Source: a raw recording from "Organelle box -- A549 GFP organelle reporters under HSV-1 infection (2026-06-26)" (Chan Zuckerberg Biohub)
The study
Live A549 human lung adenocarcinoma cells, each well carrying one GFP-tagged organelle marker, are filmed uninfected or with mCherry-tagged herpes simplex virus 1 (MOI 3). The collection lets a marker be followed over time in both conditions. For this marker there are 9 uninfected fields (well A5) and 32 infected ones (B5, C5).

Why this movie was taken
It is one uninfected control field from well A5, not chosen for what it shows. Top left: GFP-tagged G3BP1, a marker for stress granules (maximum projection, possibly not the cells' whole depth). Top right: label-free phase reconstructed from brightfield, one plane. Bottom left: the channel for the virus's mCherry, which fills infected cells, one plane; this well is uninfected. Bottom right: Hoechst (DNA), one plane. Spinning-disk confocal; 7 frames at 0, 3, 6, 9, 12, 15 and 18 h after virus was added to the infected wells; 0.352 µm per pixel. Fluorescence is reduced in size, with gamma 0.7 and fixed contrast; the brightest parts can saturate. Bleaching, drift and focus are uncorrected. Cells can move, divide or detach unseen between frames. Fields of one well may overlap and are not independent replicates.

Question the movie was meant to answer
Without virus, how do G3BP1 distribution, cell shape, cell number and nuclei look over 18 h, and does anything change?

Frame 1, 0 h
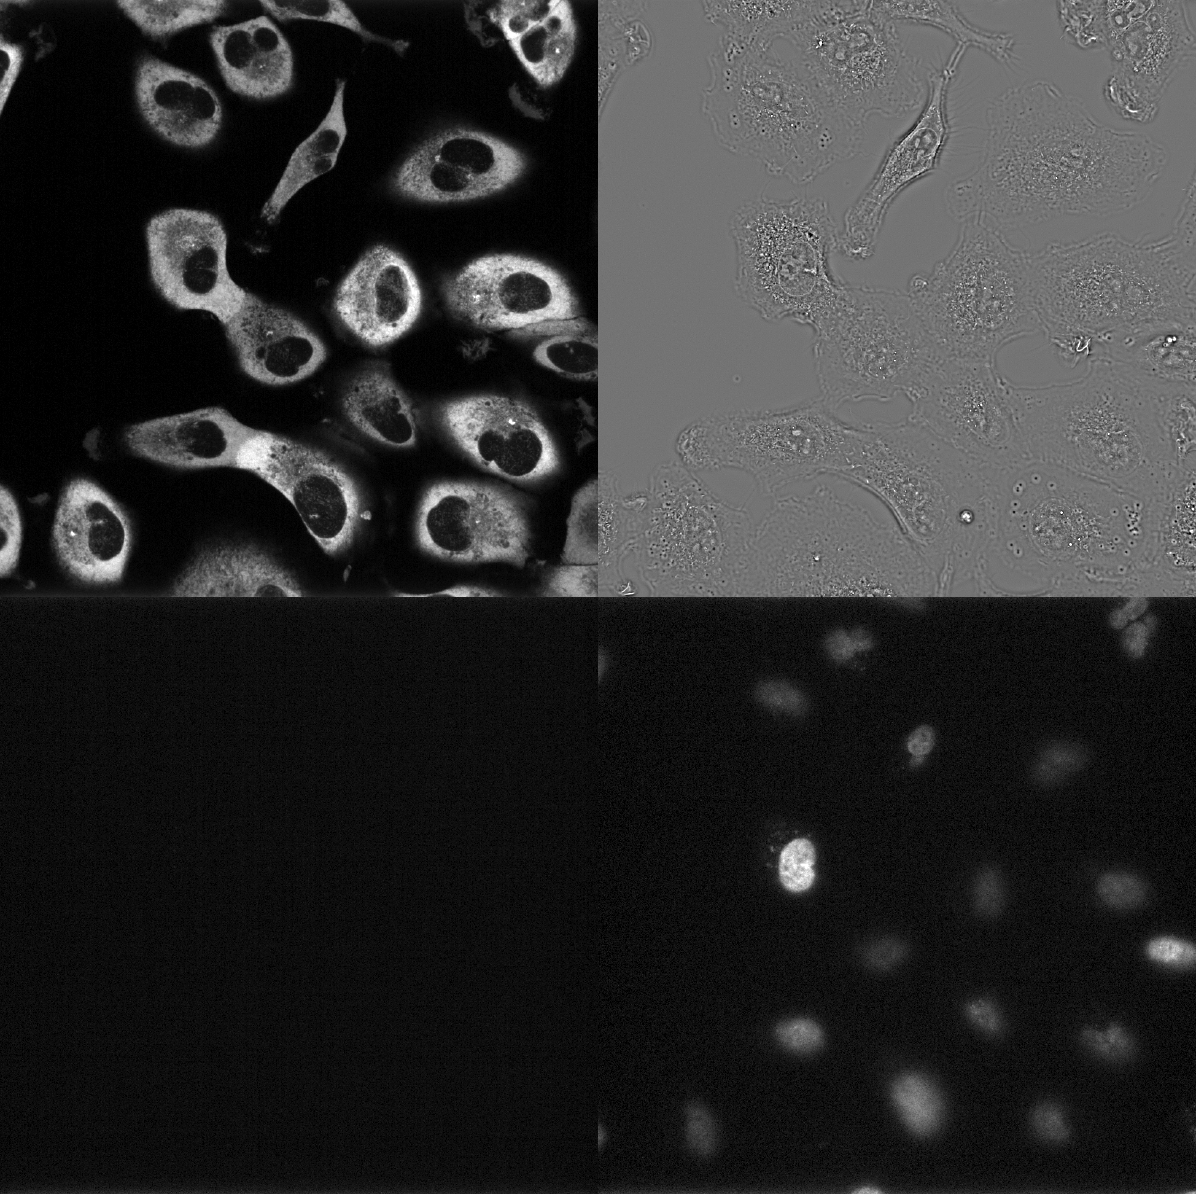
These A549 lung carcinoma cells carry GFP-tagged G3BP1, an RNA-binding protein that normally stays dissolved in the cytoplasm. In other work, when stress blocks translation initiation, for example through eIF2α phosphorylation by PKR during viral infection, ribosomes run off mRNAs and the exposed RNA drives G3BP1 to condense into stress granules. Herpes simplex virus largely counters this pathway. This virus-free well asks whether culture, the tag or repeated imaging alone alters G3BP1 or the cells.

At 0 h, G3BP1 is mostly dispersed: it fills the cytoplasm, is largely excluded from nuclei, and spares small round compartments that are probably vesicles or lipid droplets. A few cells hold one or a few bright specks near the nucleus, too sparse to suggest a general stress response; they could be small granules or aggregates of the tagged protein. The brighter patch where two cells meet is probably thicker or overlapping cytoplasm.

Most cells are flat and spread with thin margins, one is spindle-shaped, and open substrate leaves them room to move and divide. Several nuclei are lobed or apparently multiple, a sign of an irregular tumour population. Hoechst brightness varies, through dye uptake, DNA content or focus. The mCherry channel is blank, as expected without virus.

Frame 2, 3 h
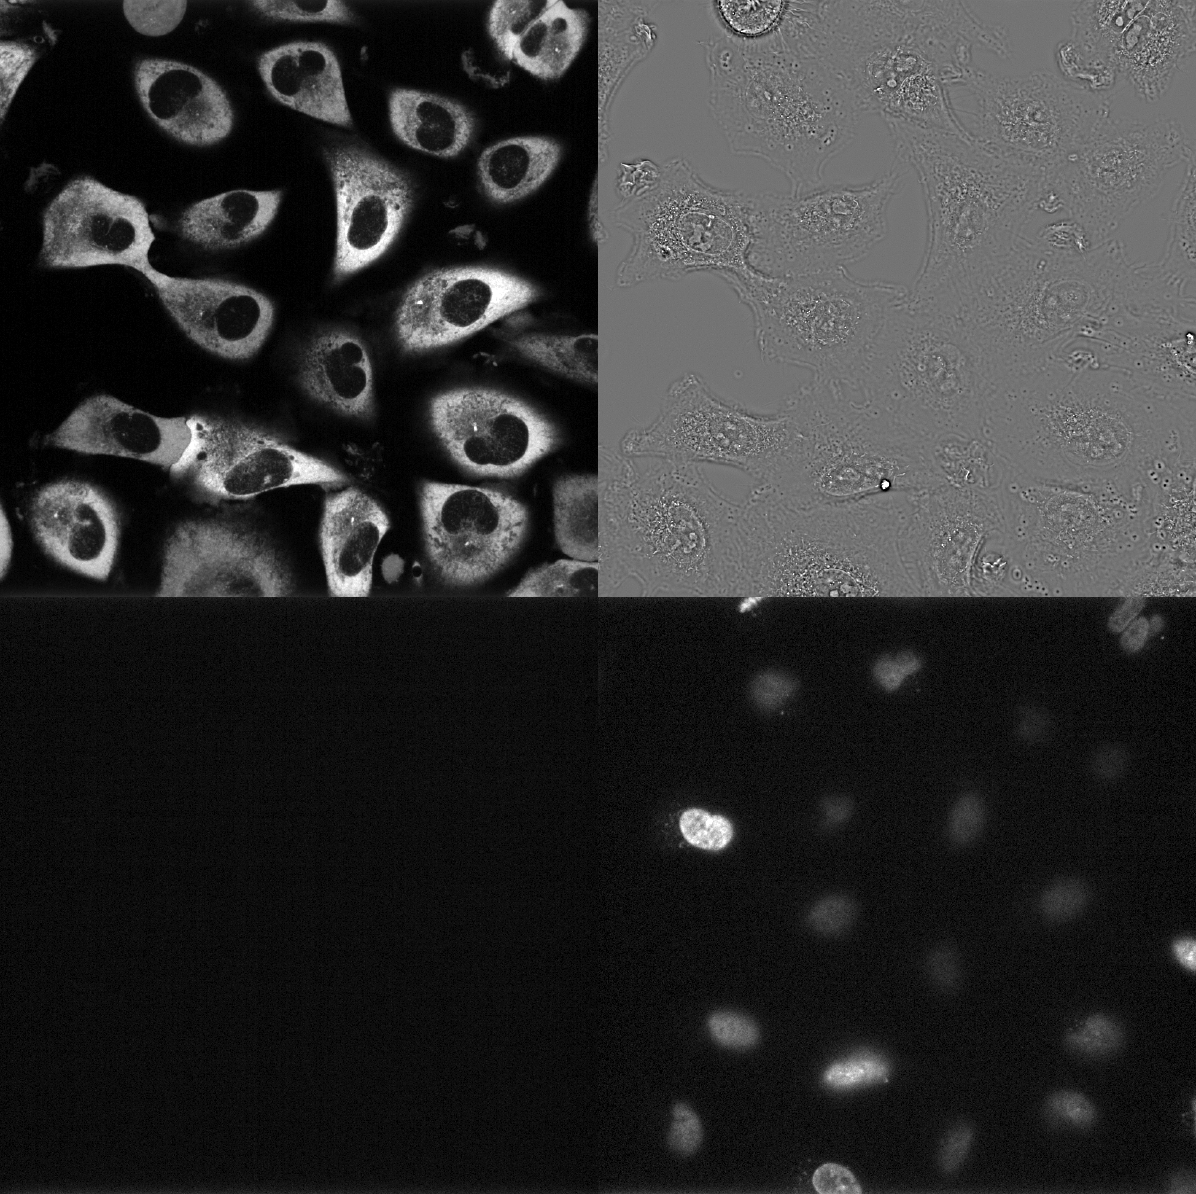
The cells keep cycling and crawling without mounting a stress-granule response. At the upper edge, one cell has rounded up, its G3BP1 is even throughout with no dark nucleus, and its Hoechst is compact and bar-like. This is probably mitosis, with the nuclear envelope broken down and G3BP1 free to mix, although the edge cuts off part of the cell. Near the upper right, two smaller cells with dim nuclei occupy the area of one larger cell with a bilobed nucleus. Division between frames is likely, but migration could also explain it.

Elsewhere, cells have shifted and reshaped, and the bridge between the left-hand pair has stretched thin. The lower pair now meets at a sharp boundary with different G3BP1 levels on each side, supporting two separate cells with overlapping or thickened edges.

G3BP1 remains dispersed in the interphase cells. The sparse specks near nuclei persist without multiplying, so a general block to translation initiation is unlikely. mCherry stays blank.

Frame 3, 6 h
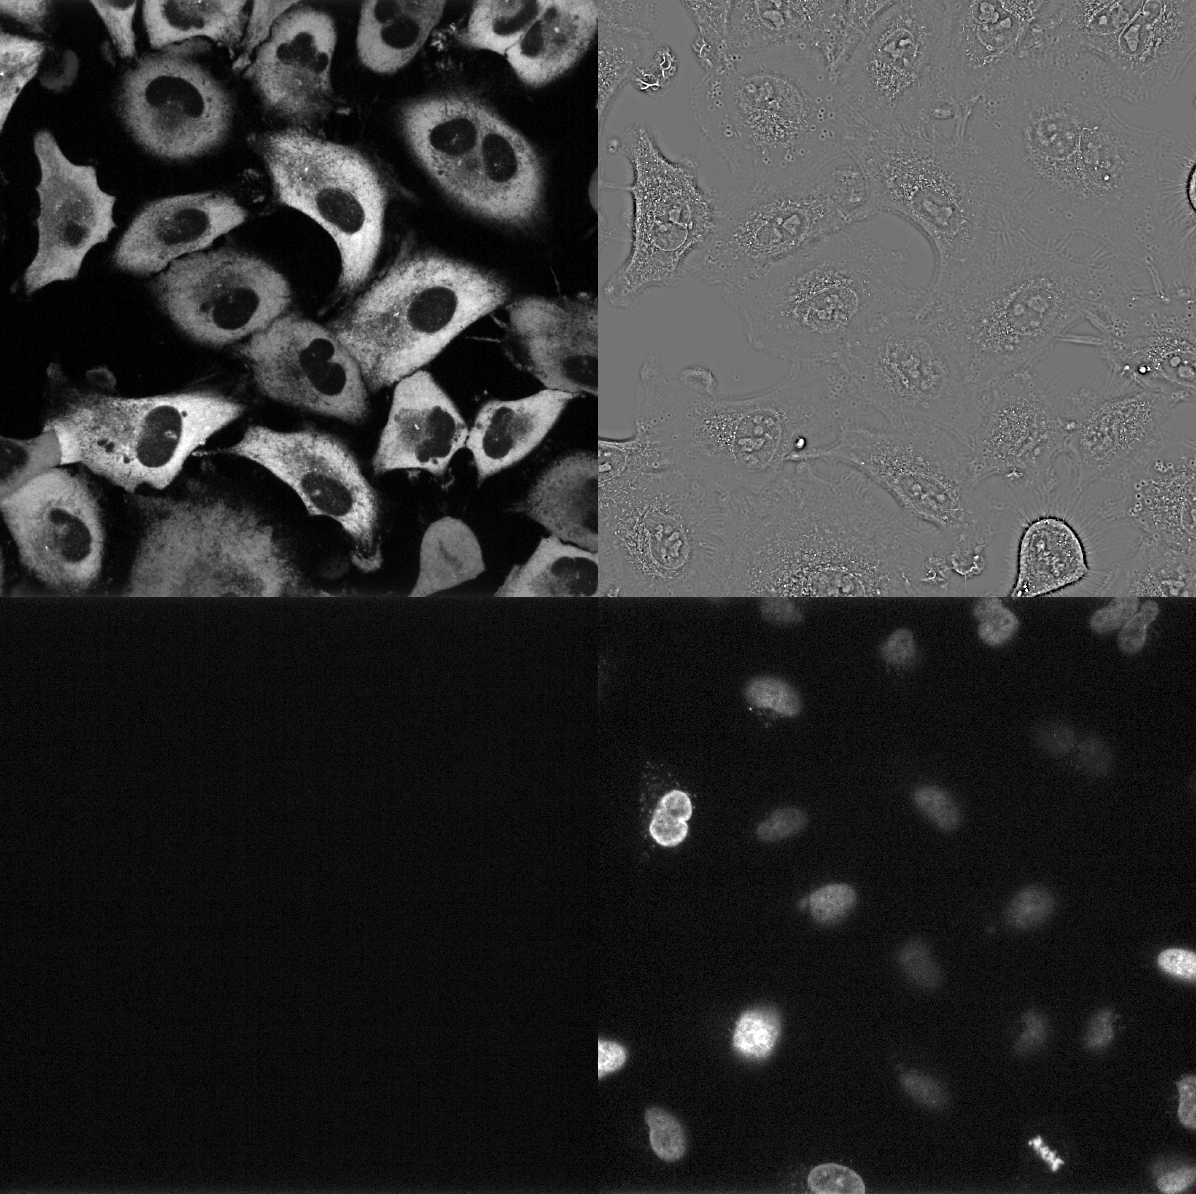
The cells keep dividing and moving while G3BP1 stays dispersed. Near the lower right, one cell has pulled in its margins and aligned its chromosomes into a compact plate, probably metaphase; G3BP1 fills the cell except a dark bar where the chromosomes exclude it. At the right edge a second cell, mostly out of view, has rounded up on radiating retraction fibres, as cells do for mitosis, though its chromosomes cannot be judged. The rounded cell at the upper edge is gone and two spread cells occupy its place, possibly its daughters. Just above the plate, two smaller cells with facing nuclei and a narrow contact have replaced a large cell with a bilobed nucleus, so they are probably its daughters.

The presumed upper-right daughters now appear to share one continuous cytoplasm with two nuclei. My 3 h reading of a division may therefore need revising: cytokinesis may have failed late, though fusion or tight overlap could look the same.

The left-hand bridge has parted, and the freed cell has contracted between its anchored corners. Its nucleus barely shadows G3BP1, probably because the thickened cell places cytoplasm over it.

The few specks near nuclei persist without a widespread increase, giving no sign of a general stress response. mCherry stays blank.

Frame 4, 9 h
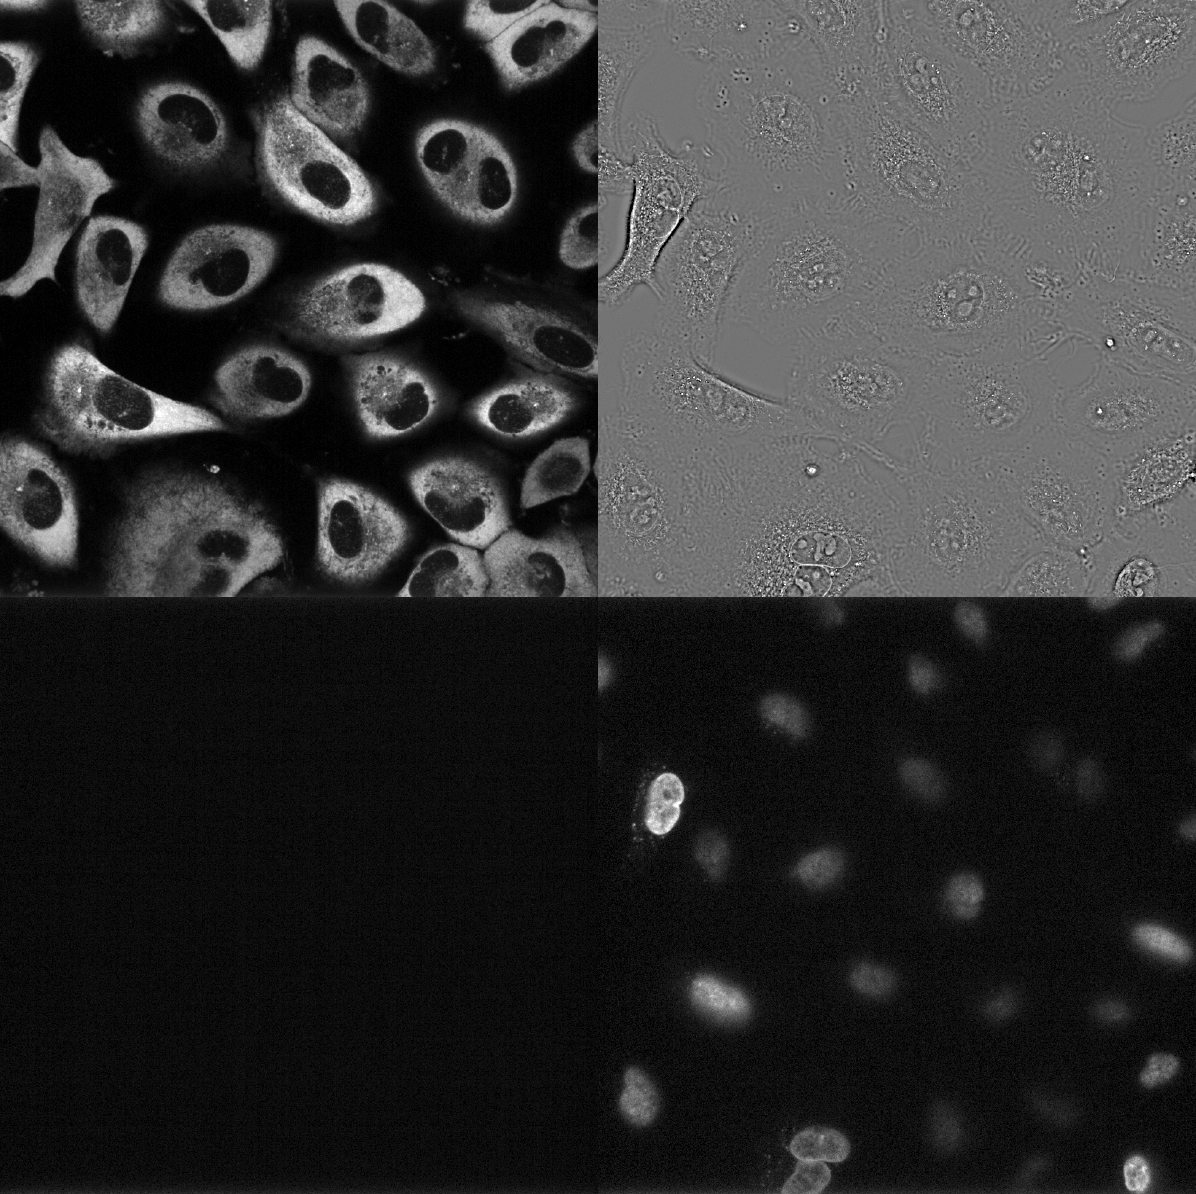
The cells finish or leave mitosis and keep rearranging, with G3BP1 still dissolved in the cytoplasm. The metaphase plate near the lower right is gone, and a small cluster of interphase cells now occupies that region. Two that touch there, with dim, indented nuclei, are plausible daughters, since the dividing cell's nucleus was also fairly dim and indented before mitosis. The two brighter nuclei nearby more likely belong to neighbours already at the right edge at 6 h that have moved in; the 3 h gap leaves both readings unproven. At the right edge, two spread cells now stand where one had rounded up, so that cell has probably divided too. The pair above the plate's position has lost its narrow contact, and its nuclei have moved from about 25 to about 42 µm apart, as daughters would after abscission.

The upper-right cell still holds two nuclei, now slightly farther apart in one smooth outline, which strengthens the binucleate reading. The large flat cell at the bottom also shows two adjoining nuclei.

Many cells look rounder and more separate by G3BP1, yet phase still shows thin spread margins. The fluorescence probably samples a higher depth, which would also sharpen nuclei and vesicle shadows, so I would not call this retraction. The specks remain few, and mCherry stays blank.

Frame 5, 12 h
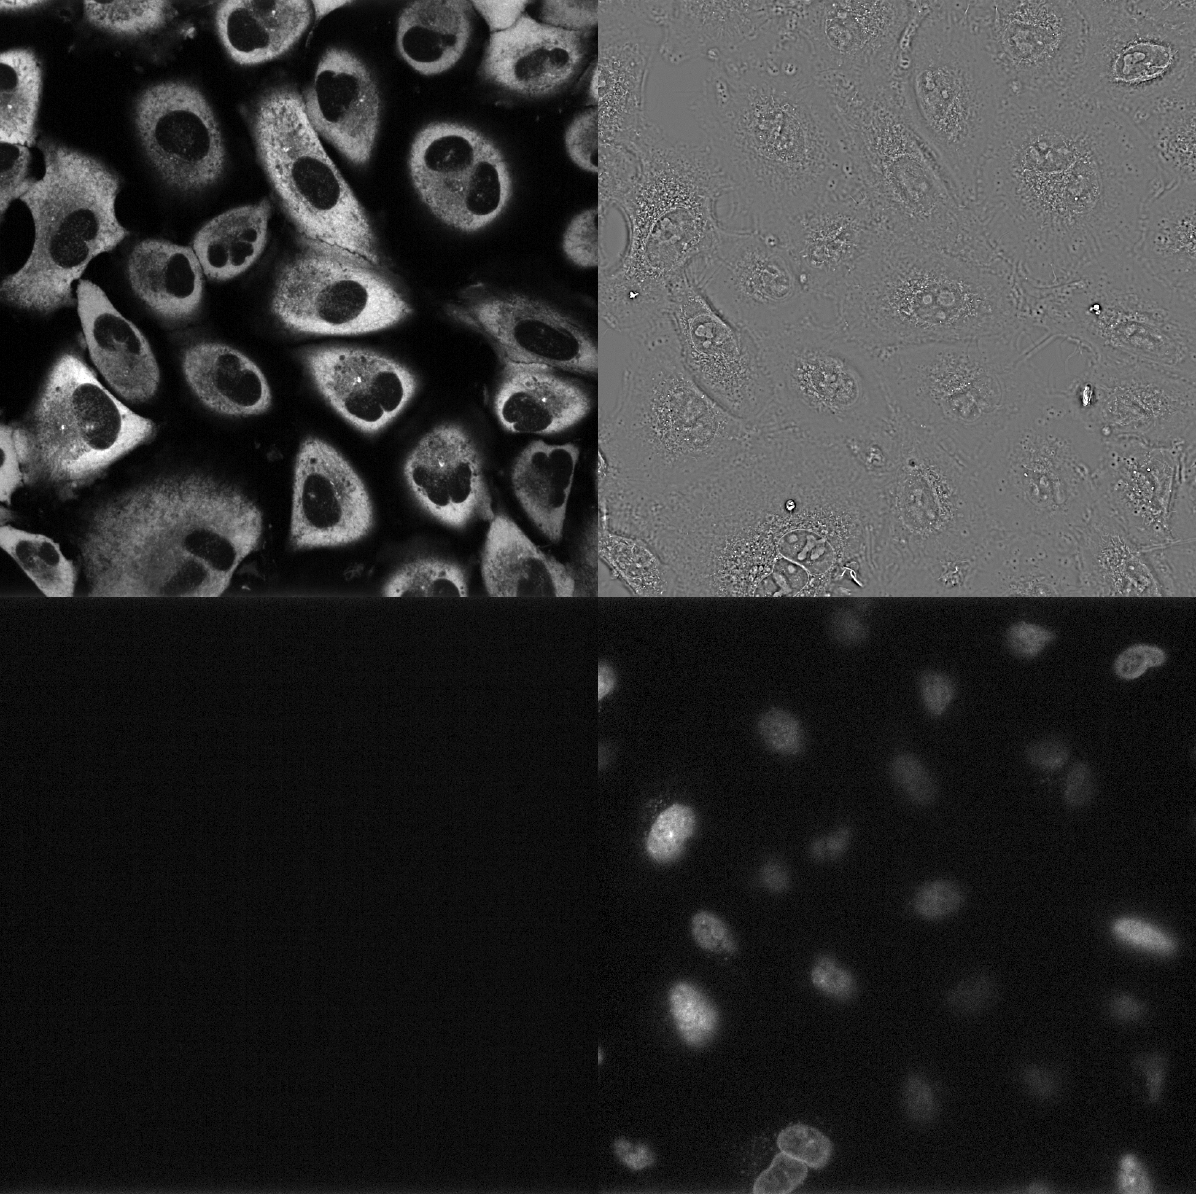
The cells keep proliferating and respreading, with G3BP1 still dissolved in the cytoplasm. Left of centre, two smaller cells pressed along a narrow contact have replaced one larger cell, so division between frames is likely. One presumed daughter has a nucleus split into several lobes, which could reflect uneven chromosome segregation or nuclear reassembly, though the mitosis itself was not captured.

The freed, contracted cell on the left has flattened again: its edges have lost their strong phase contrast and its nucleus now clearly excludes G3BP1. This supports the earlier view that thick cytoplasm hid the nucleus. Its concave edges between anchored corners suggest tension carried by actomyosin. Below it, the bright cell has pulled in its long tail.

The upper-right cell remains binucleate, making failed cytokinesis or fusion more likely than overlap. Several specks sit beside nuclear indentations, probably near the centrosome; stress granules would usually scatter more widely, so aggregates or lysosomal material seem plausible. mCherry stays blank.

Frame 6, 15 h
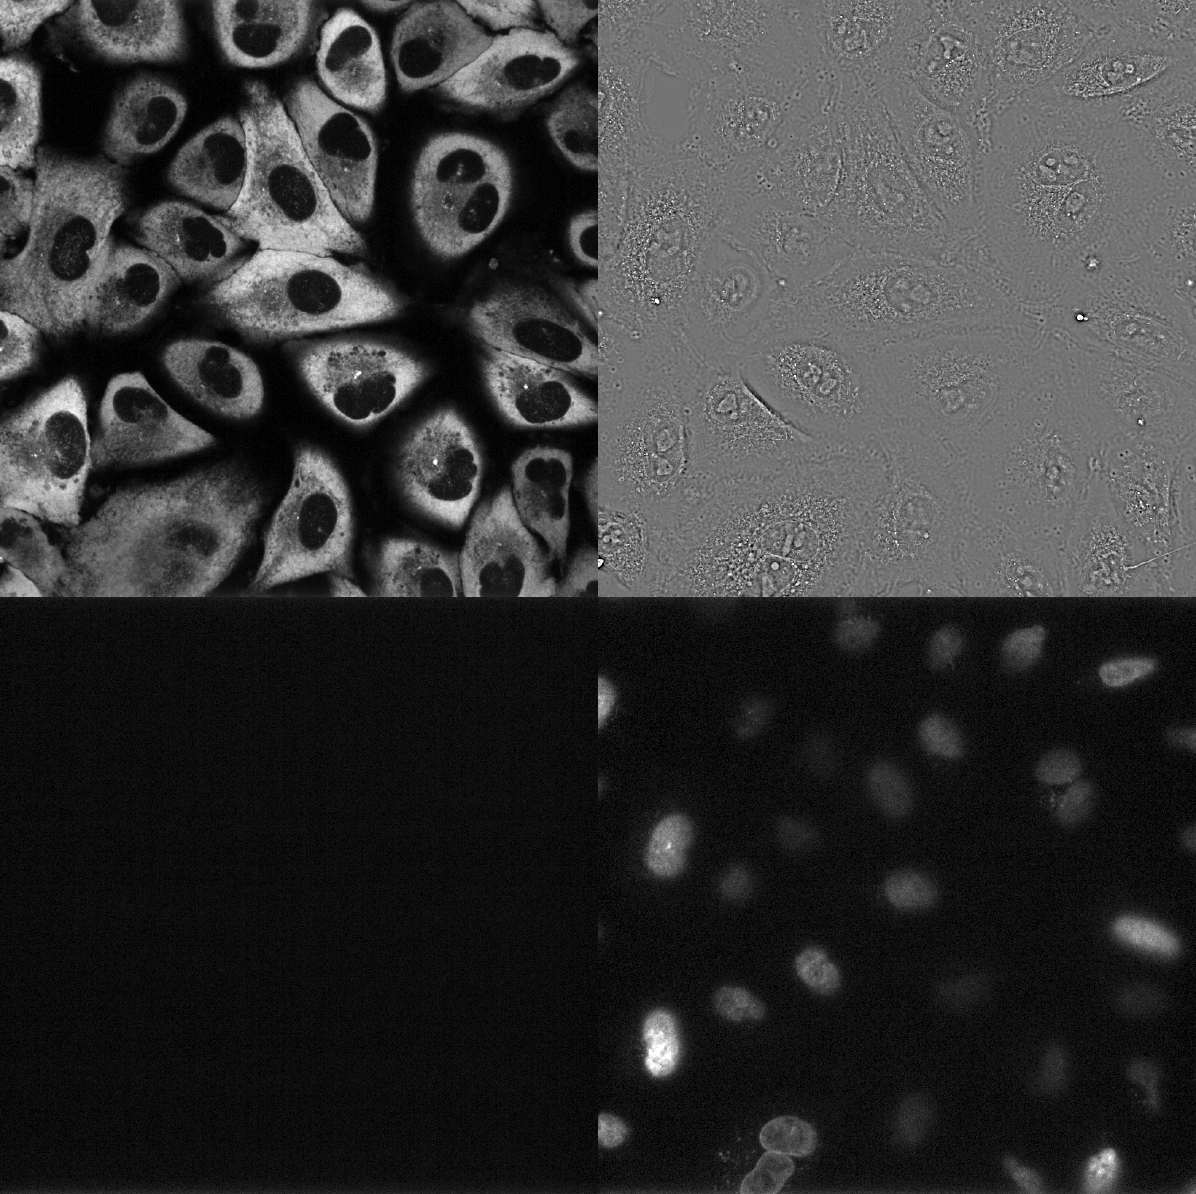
The population keeps dividing and crawling into open space, with no sign of a stress response. Left of the long central cell, two smaller cells with dim nuclei have replaced one larger cell with a brighter nucleus. They are probably its daughters, with mitosis hidden between frames.

The earlier presumed daughters have spread and moved apart. The multilobed nucleus in one now looks more consolidated, so its lobes probably belonged to one irregular nucleus that is still remodelling, which weakens the case for missegregation. The concave-edged cell beside them has spread and filled its gap, and the spindle cell below has become a broad fan, as crawling cells do when they repolarise.

The perinuclear specks persist without scattering; one looks larger beside a more obvious cluster of vesicles, which favours aggregates or lysosomal material. G3BP1 veils the large binucleate cell's nuclei, but Hoechst still outlines both, so overlying cytoplasm or focus is likelier than nuclear entry. A bright, coarsely textured nucleus at lower left could be nearing mitosis or simply in better focus. mCherry stays blank.

